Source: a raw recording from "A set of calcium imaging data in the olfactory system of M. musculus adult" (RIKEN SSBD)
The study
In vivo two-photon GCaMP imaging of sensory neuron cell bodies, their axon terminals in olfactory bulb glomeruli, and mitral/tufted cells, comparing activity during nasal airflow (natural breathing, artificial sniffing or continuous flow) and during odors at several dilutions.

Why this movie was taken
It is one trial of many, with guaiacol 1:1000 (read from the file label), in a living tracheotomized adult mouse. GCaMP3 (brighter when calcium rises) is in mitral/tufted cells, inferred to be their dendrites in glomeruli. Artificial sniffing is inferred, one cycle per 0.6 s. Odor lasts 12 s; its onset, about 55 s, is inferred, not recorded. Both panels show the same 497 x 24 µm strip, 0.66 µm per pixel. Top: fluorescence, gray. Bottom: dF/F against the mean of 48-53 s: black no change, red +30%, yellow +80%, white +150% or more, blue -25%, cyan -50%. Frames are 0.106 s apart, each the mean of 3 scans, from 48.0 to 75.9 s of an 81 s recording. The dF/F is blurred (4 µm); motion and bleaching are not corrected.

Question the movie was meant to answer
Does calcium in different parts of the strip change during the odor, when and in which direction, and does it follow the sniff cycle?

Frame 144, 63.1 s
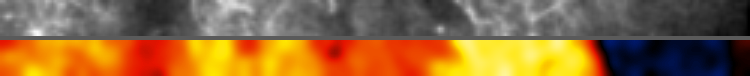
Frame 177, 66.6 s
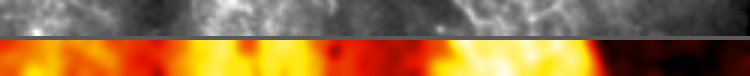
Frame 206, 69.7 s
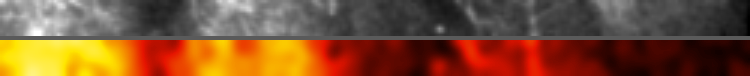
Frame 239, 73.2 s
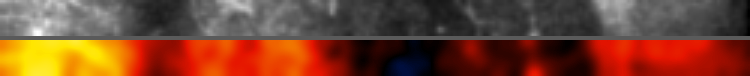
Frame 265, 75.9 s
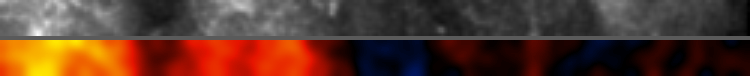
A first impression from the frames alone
Odor-off dip, then a smooth rebound to a plateau with almost no sniff rhythm. Seen: after the last odor sniff peak (about 100% at 68.3 s) calcium drops to about 28% at 69.1 s, climbs to 62% by 69.7 s and holds about 70-80% until 71.7 s, while the equally strong second domain only clears. The bright end domain shows a full sniff cycle during the climb, so airflow continues. Known: GCaMP3 decay is too fast to create a secondary rise. Inference: the dip and rebound suggest a post-odor state generated within this glomerulus's circuit (release from inhibition, or self-sustained depolarization through dendritic glutamate and electrical coupling). A second, slower sensory input is the main alternative. The notes say the pattern recurs in three other trials.

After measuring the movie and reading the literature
Glomerulus reactivates after odor, with reversed sniff rhythm
In all four recordings of one strip of one mouse's olfactory bulb, one strongly responding spot lit up again about one second after a 12-second guaiacol exposure ended, and its small sniff-by-sniff signal then ran nearly opposite to before and during the odor; the cause is untested.

Cause first: it is untested. No sensory-terminal movie, odor or airflow record, drug or air-only control was available, and all four movies repeat one field with one odor.

What is seen is solid. In domain B, calcium follows every sniff during guaiacol, falls after the last odor peak from 101% to 28%, climbs to 66-79% for about two seconds, then declines slowly (color scale). This occurs in 4 of 4 trials, with half-rebound 1.16-1.17 s after the last odor peak despite different onsets. All 120 tiles of the domain take part.

Two parts of the reading change. The dip is ordinary clearing: B falls to 28-34% of its last peak when the strong neighbour C is at 30-42%. And the rhythm is not lost: it passes a minimum and returns reversed. B and D, the airflow-following end domain, correlate negatively in 45 of 45 sniff cycles after the rebound begins, against 0 of 46 at baseline and 0 of 68 during odor.

Could processing have made this? Averaging three scans leaves nearly six samples per sniff. The lag is the same in five decodings, including the separate color panel, exceeds shuffled data, and detrending returns an injected in-phase signal correctly. GCaMP3 is slow, but a fixed filter cannot reverse phase midway. The excerpt ends at 75.9 s, so recovery is not seen, and the strip is only 24 µm high.

Evidence against a private state of this glomerulus: at offset A steps up about 34 points and D's sniff signal overshoots baseline. A and mid already run near antiphase during odor in 4 of 4 trials, and the weak rhythms of C and A shift at offset. B's lag also drifts in the first second of the rebound. Subtracting A fully from B leaves the rebound but moves the phase by 17-36 degrees.

I favour, narrowly, post-odor excitation shaped by bulb inhibition or feedback (about 45%), because C only clears and B's later lag stays nearly flat while its signal about halves. Rebounding or lingering sensory input is almost as likely (about 40%); a delivery effect is not excluded.

Post-odor activity is known. The nearest paper opened, PMC13066794, shows it in mouse mitral/tufted glomeruli; PMC3578271 shows OFF and rebound responses in juxtaglomerular cells. What I did not find is one domain that clears, re-excites and reverses its sniff phase. The probable source paper, on phase coding, could not be read and may show it.

Decisive test: image sensory terminals of this glomerulus with odor and airflow recorded, and stop airflow at odor offset.

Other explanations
1. Sensory input effect (about 40%): sensory neurons rebound from adaptation, depolarization block or odor inhibition, or respond late to residual sticky guaiacol; a clean-air sniff that washes odor from the mucosa could give the reversed phase. For: D's overshoot, A's step and phase shifts in C and A at the same time; late responses of weakly driven glomeruli are known. Against: C only decays; A is antiphase already during odor; the later lag in B is flat. Not testable here.
2. Odor delivery (residual pulse, valve or flow change; about 10%). For: stimulus and airflow unrecorded; D's sniff amplitude doubles over the first few sniffs. Against: mid and C do not reactivate; the rebound lasts seconds. Not excluded.
3. Signal from a neighbour or other labelled element (about 4%). Against: subtracting up to 1.0 x A from B leaves the rebound (0.66-0.91) and a strongly shifted phase (-119 to -143 deg); B's rebound follows its odor map. The phase moves by 17-36 deg with that full subtraction, so a small admixture is possible, and light from outside the strip or plane cannot be judged.
4. Motion, focus, bleaching, display, averaging (about 1%): see controls; a multiplicative motion signal would not reverse between baseline and post-odor.
5. Active undershoot at the dip: not needed.
6. Self-sustained dendritic glutamate or electrical coupling: possible, not distinguishable here; part of the circuit estimate.

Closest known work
Nearest opened: PMC13066794. Same: mitral/tufted glomerular calcium in mouse changes after odor offset for seconds, tentatively attributed to release from local inhibition or to feedback. Differs: stress on nearly exclusive ON and OFF ensembles, while B is strongly ON and again active OFF; no sniff-phase analysis in the passages read. Left as new: one domain that clears, re-excites and reverses its sniff phase.
PMC3761593, Patterson et al. 2013 'odor afterimage' (tried, not open): title and citations only.
PMC3578271 (opened at passages): OFF responses and rebound firing in juxtaglomerular cells; following of offset shown by varying duration. Differs: OFF or inhibited cells, no phase.
PMC7378796 (opened at passages): sniff-locking of mitral and tufted cells diverges, and putative mitral cells shift phase with odor. Differs: no reversal after offset in passages read.
PMC6597857 (opened at passages): inhalation-linked suppression in some mitral/tufted cells, also with clean air. Differs: not post-odor.
PMC8578712 (opened at passages): glutamate block delays inhalation-linked calcium by about 255 ms, so weak drive can be late. Differs: during odor.
PMC3610170 (opened at passages): offset responses can arise from sniff bursts; here the rhythm is fixed at 0.6 s.
PMC4585128 (opened, no match for offset terms).

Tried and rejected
Rejected: active undershoot at the dip (B clears like C); rhythm hidden by indicator saturation (B shows strong rhythm at higher values in odor); pure spread from A (subtraction); motion or duplicated frames; reversal from detrending (injection), decoding (five versions) or noise (shuffle); rebound limited to part of B (120 of 120 tiles).
My own first wording corrected: phase change is not unique to B, since A and mid reverse during odor and C and A shift at offset.
Not decidable: input versus circuit, airflow rebound, mitral versus tufted dendrites, and whether the phase change is an advance or a delay.

